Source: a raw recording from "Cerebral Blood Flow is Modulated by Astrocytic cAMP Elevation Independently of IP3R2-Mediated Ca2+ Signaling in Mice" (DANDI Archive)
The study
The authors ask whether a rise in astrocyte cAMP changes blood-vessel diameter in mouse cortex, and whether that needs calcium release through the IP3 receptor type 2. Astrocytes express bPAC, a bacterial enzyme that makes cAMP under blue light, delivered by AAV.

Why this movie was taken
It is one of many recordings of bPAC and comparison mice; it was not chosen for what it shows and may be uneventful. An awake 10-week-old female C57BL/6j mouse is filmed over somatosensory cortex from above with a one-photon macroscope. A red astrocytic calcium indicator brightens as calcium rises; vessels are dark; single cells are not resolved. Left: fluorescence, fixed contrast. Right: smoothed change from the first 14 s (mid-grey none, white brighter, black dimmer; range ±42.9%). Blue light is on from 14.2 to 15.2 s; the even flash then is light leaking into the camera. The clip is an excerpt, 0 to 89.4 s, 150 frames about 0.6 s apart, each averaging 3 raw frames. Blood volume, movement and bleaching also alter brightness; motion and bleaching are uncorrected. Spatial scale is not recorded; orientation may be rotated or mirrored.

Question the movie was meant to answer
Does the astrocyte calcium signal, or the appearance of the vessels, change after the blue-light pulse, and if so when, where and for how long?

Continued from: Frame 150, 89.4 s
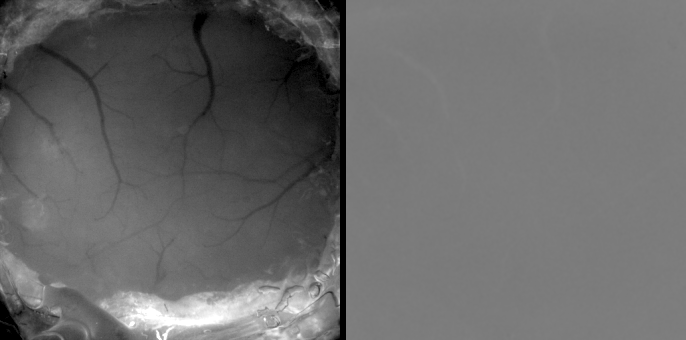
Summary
Astrocytes fill the cortex and wrap its vessels. They store calcium in the endoplasmic reticulum and pump it back after release. In these astrocytes blue light should make bPAC raise cAMP, which is not imaged.

Before the light, the signal fell from about 5% above the reference level in the first two seconds and rose again to 3% at 12.0 s. From 14.4 s leaked light masked the tissue, but the cortex outpaced bone and rim by 15.0 s and kept brightening after the pulse, peaking near 16.2 s. It then dimmed together, with no visible front, to 9-19% above baseline at 20.4 s and, after a one-second halt, 5-13% at 23.4 s, probably as pumps cleared calcium. Irregular tissue-wide swings followed on a slowly falling level, cresting near 29, 32, 37, 46, 51, 61 and 79 s; blood volume probably takes part in them. The cortex ended about 1.5% below baseline. The large vessels never measurably widened.

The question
The movie answers this partly. The astrocyte signal very probably rises with the light: it emerges from the leak at 15.0-15.6 s, peaks near 16.2 s, involves almost the whole exposed cortex, is strongest where resting indicator is brightest, and falls mostly by 23.4 s. Frames 15.6-23.4 s show this best. Leak hides the onset and the display ceiling hides the peak. Four other bPAC recordings, two from this mouse, peak at 16.2-16.8 s too. One comparison mouse shows only leak and then falls 10% or more below its reference, which speaks against indicator photoactivation and startle. A surge before its pulse was already fading, however, so one control cannot exclude them. The timing suits bPAC: in neurons, cAMP responses to a brief flash peak within about 1.2 s and halve in about 10 s [PMC8522238].

The later swings cannot be assigned to the pulse. No dilation appears. Vessels darken against the tissue until 17.4 s, a second past the tissue peak, perhaps from slightly more blood. Trunks later look up to 4-5% narrower around 37, 60 and 77 s, but a 2% narrowing preceded the light and this is near the measuring limit. IP3 receptor dependence is not tested.

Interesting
Two ragged islands respond weakly in every large rise (20.4 and 60.0 s), with about 70-75% of their neighbours' change in the larger one, and recur in the same mouse's other recordings. Both are slightly brighter than their surroundings at rest, so simple lack of indicator is less likely. Their absolute gain is also 10-20% lower, so extra calcium-insensitive fluorescence cannot be the whole cause. Aggregated indicator or reactive astrocytes are guesses. Histology for indicator, bPAC and GFAP, plus two-photon imaging, would test them.

The late swings are irregular, about 3 to 18 s apart, and shared across the cortex, and their pattern drifts from that of the light response until the far side gains most at 78.6 s. Arousal-driven noradrenaline is a moderate-confidence guess. Pupil and movement tracking, longer pre-light recordings and adrenergic blockade would test it.

The trunks turn pale about half a second before many of these crests (35.4, 45.0 and 78.0 s) and dark as the tissue drops (30.6 and 46.8 s). No sideways shift or focus change was measurable, so blood leaving and refilling the cortex probably drives part of the swings, with moderate confidence. In other work, such vascular changes alter even calcium-insensitive fluorescence [PMC12119086]. A calcium-insensitive reference channel and labelled plasma would decide.

